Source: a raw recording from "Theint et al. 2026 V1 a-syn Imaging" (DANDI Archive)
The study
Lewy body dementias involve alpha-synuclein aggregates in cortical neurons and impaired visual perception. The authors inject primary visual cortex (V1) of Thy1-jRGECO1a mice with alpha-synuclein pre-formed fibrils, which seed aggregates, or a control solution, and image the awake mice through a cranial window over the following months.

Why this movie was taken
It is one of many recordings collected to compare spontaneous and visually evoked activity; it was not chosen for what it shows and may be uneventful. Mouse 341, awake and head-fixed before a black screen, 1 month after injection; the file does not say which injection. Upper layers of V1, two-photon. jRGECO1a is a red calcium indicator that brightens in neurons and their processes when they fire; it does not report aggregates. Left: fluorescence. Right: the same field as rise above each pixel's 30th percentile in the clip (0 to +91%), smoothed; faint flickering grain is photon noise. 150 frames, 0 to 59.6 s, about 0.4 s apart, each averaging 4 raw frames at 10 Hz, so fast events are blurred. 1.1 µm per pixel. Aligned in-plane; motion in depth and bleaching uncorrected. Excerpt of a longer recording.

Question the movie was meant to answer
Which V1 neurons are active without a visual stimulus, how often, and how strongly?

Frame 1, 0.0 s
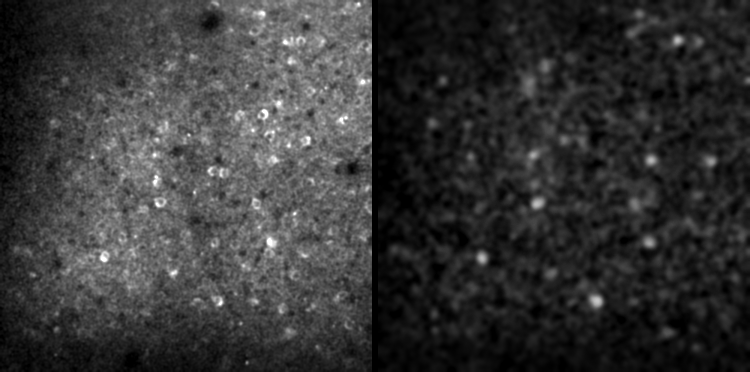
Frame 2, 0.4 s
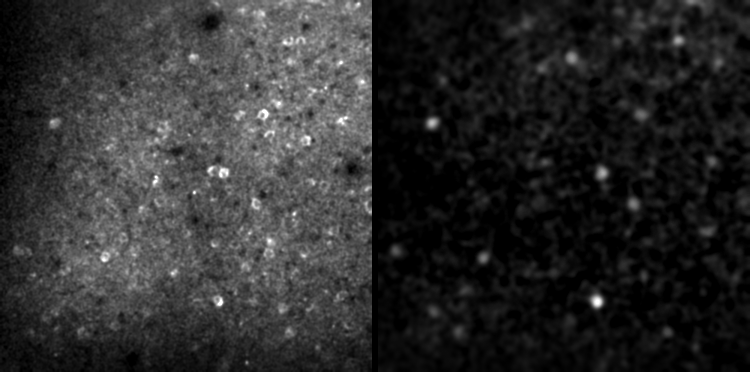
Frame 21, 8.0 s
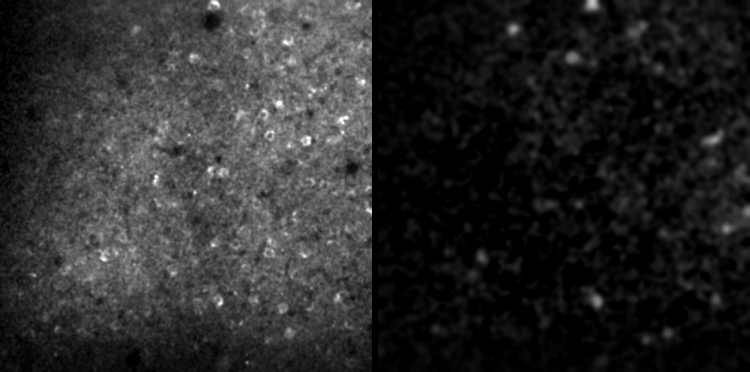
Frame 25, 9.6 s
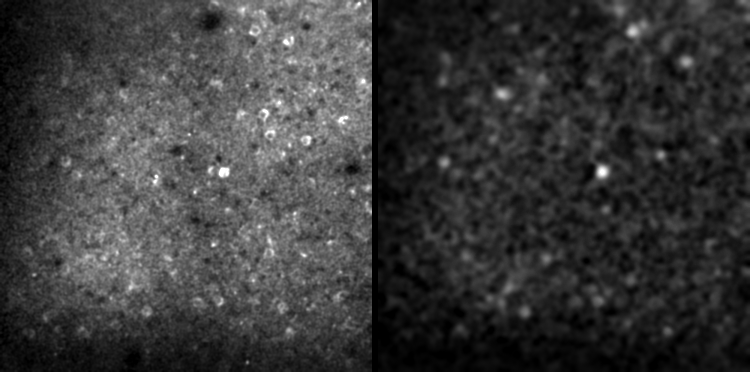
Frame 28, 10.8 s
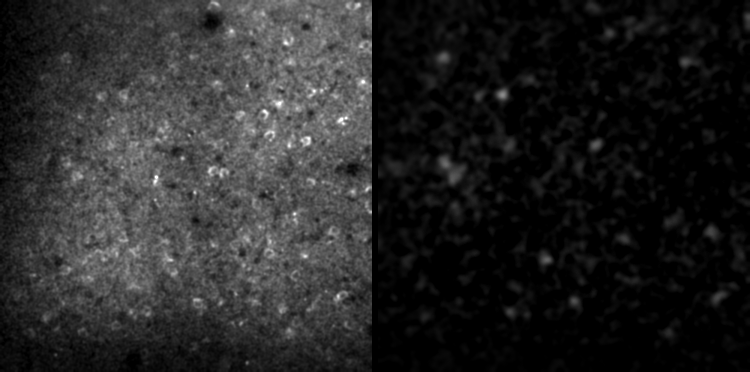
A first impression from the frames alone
Low-field neighbours alternate in long spells. Frames: in the frames shown, the right soma is the active one at 0.0-0.4, 3.2, 8.0 and 8.4 s; the left at 10.0, 10.8, 16.8, 19.6, 20.4, 35.6 and 36.0 s; the right again at 37.2, 44.0, 50.8-52.4, 56.0 and 57.6 s, interrupted by the left at 46.4-47.6 s. Both are clearly raised together only at 59.6 s. The notes mention only three of these moments. Inference: this goes beyond independent firing and looks like seconds-long turns, which competing inputs or mutual inhibition through interneurons could produce. The main rival is depth: each cell could be better in plane at different times, and the left cell's spells include frames where fine texture shifts.

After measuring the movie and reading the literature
Neighbouring neurons' turn-taking not shown beyond chance
Two neighbouring mouse visual-cortex neurons mostly fire at different times during one minute, but they fire together about as often as two unrelated sparse neurons would, so real turn-taking is not shown, although one minute is too short to rule out a weak form.

First, the limits. The claim needs overlap below chance, unusually long spells, a repeat, and a depth control. Overlap came out at chance, spells pass only at some thresholds, the repeat is unclear, and the depth control cannot be run without a z-stack. The clip is also short: simulated complete alternation in 5- to 20-s blocks was detected in only 27-60% of clips by correlation. My negative therefore rejects strict turn-taking, not a weak tendency.

What is seen: two neighbouring neurons at the lower edge of the field, about 23 µm apart, are both active, with 8 bouts on the left and 11 on the right. Most frames the reader listed hold. The left cell's events look like real firing: its soma fills and processes leaving it light up. The exclusivity is overstated. Both are up at 51.6-52.4 s, inside the supposed right-only spell, as well as at 59.6 s.

Overlap is what independent cells would give: 4 frames against 3.6 expected, with correlation -0.085 (shift P 0.21) and no anticorrelation at slower scales. Against this reading, exclusive spells are long at thresholds 0.24-0.30 (P 0.007-0.025), also with a shuffle that keeps bouts and gaps (P 0.011-0.015). At 0.15-0.20, or with a wider neuropil ring, they are ordinary by circular shift. The pair was chosen by eye: 12% of 86 neighbouring pairs pass P<0.05 and 15% have mean spells as long as 9.3 s.

The same two somata appear in rec_16235951 a month later (image match 0.79). Correlation is -0.096 (P 0.20), with ordinary spells at the same neuropil setting (P 0.17-0.46). Pooled over both clips, correlation has P 0.11, overlap is 6 frames against 7.0, and spells reach P 0.012 at threshold 0.25. At full neuropil subtraction the pooled correlation is -0.15 (P 0.010), but it is positive without subtraction. The sign thus depends on an analysis choice.

Cause is untested. The silent cell stays at baseline when its neighbour fires, neither showing nor excluding inhibition. Depth is not needed, as landmarks and residual shifts are alike in left and right frames, but image texture does change with left events, so it is not excluded. Averaging could not create seconds-long turns; a 60-s excerpt with few bouts easily could.

The source paper could not be opened. The nearest paper opened reports near-zero spontaneous pair correlations in awake V1 (mean 0.023). Nothing new remains.

Conclusion, for this one pair: the firing is real, and turn-taking beyond chance is not shown.

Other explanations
1. Competing inputs or mutual inhibition through interneurons, weak (about 12%). For: spell statistics above; r slightly negative in both clips after subtraction. Against: co-activation at 51.6-52.4 and 59.6 s; overlap at chance. While L fires strongly R stays -0.11 to 0.11 (quiet 0.01, sd 0.05) and L averages 0.02 while R fires (quiet 0.02), though an indicator at baseline could hide suppression. Mechanism untested.
2. Depth shifts trading one cell for the other (about 8% as main cause). For: texture components explain 42% of L variance, template correlation falls with L (r -0.48), an L-versus-R texture classifier reaches 68% (shift P 0.04), and R looks more ring-like in some L frames. Against: residual in-plane shifts at most 0.5 px; quiet-frame r +0.21 (shared neuropil could add to this); R crescent not lower in strong L frames (MW P 0.18, 6 frames); landmark contrast 1.04 vs 1.02. L-minus-quiet shows a filled soma with processes leaving it and a few other cells; the process ROI follows L (r 0.41), not R (0.08). Regressing 4 texture PCs makes r -0.27 (local) or -0.14 (wide): more negative, against my reading and against depth creating the anticorrelation, but these PCs contain L-locked signal.
3. Slow states favouring different cells (about 10%). R is active mainly at 0-10 and 50-60 s. Needs behaviour data.
4. Neuropil subtraction (can create the negative sign): r goes +0.05, -0.08, -0.14 here and +0.09, -0.10, -0.17 a month later as the coefficient goes 0, 0.7, 1.
5. Processing: averaging 4 frames blurs fast order and could add overlap, not seconds-long turns; a 60-s excerpt of 300 s with 8-11 bouts per cell can easily produce chance turns. Per-clip contrast and the dF/F panel were not used.

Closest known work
Nearest opened: PMC4338011: two-photon spontaneous activity in mouse V1; awake mean pairwise r 0.023 over 26,350 pairs, strongest for nearby cells. Same: near-zero pair correlations; differs: population values, no pair turn-taking. Nothing is left as new here.
PMC7604497 (opened): model of feature-specific suppression between excitatory V1 neurons, citing Chettih & Harvey 2019 (PMC6682407, tried, could not be opened). Differs: causal perturbation, not spontaneous alternation.
PMC5911487 (opened): stimulating single V1 cells activates <0.75% of neighbours; a few are suppressed. Differs: causal stimulation.
PMC8643497 (opened): fibril-seeded mice, S1; pairwise correlations unchanged at rest, raised in whisking. Differs: striatal seeding, other cortex.
PMC7318612 (opened): z-motion artefacts; somata change relatively little with a few µm. Bears on rival 2.

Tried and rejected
A local-background pipeline gave this pair r = -0.22, shift P about 0, but it made close pairs negative in every movie (median r -0.07 to -0.12 below 30 µm), because each cell's background contains its neighbour; rejected. With cells masked out of the ring the median near-pair r is positive in all six movies (0.02 to 0.14). Same pair at 2 months: overlap 4 vs 7.9 (P 0.07) at threshold 0.15, 2 vs 3.5 (P 0.35) at 0.25; with no neuropil subtraction spell P 0.035 at threshold 0.20; at 1.0x r -0.17, P 0.07. Main movie at 1.0x: r -0.14, P 0.07; spell P 0.004-0.007 at 0.22-0.28. With no subtraction, spell P is 0.007 at 0.28-0.30. Event-run counts not unusual. Two scripts failed (end of) and were rerun.

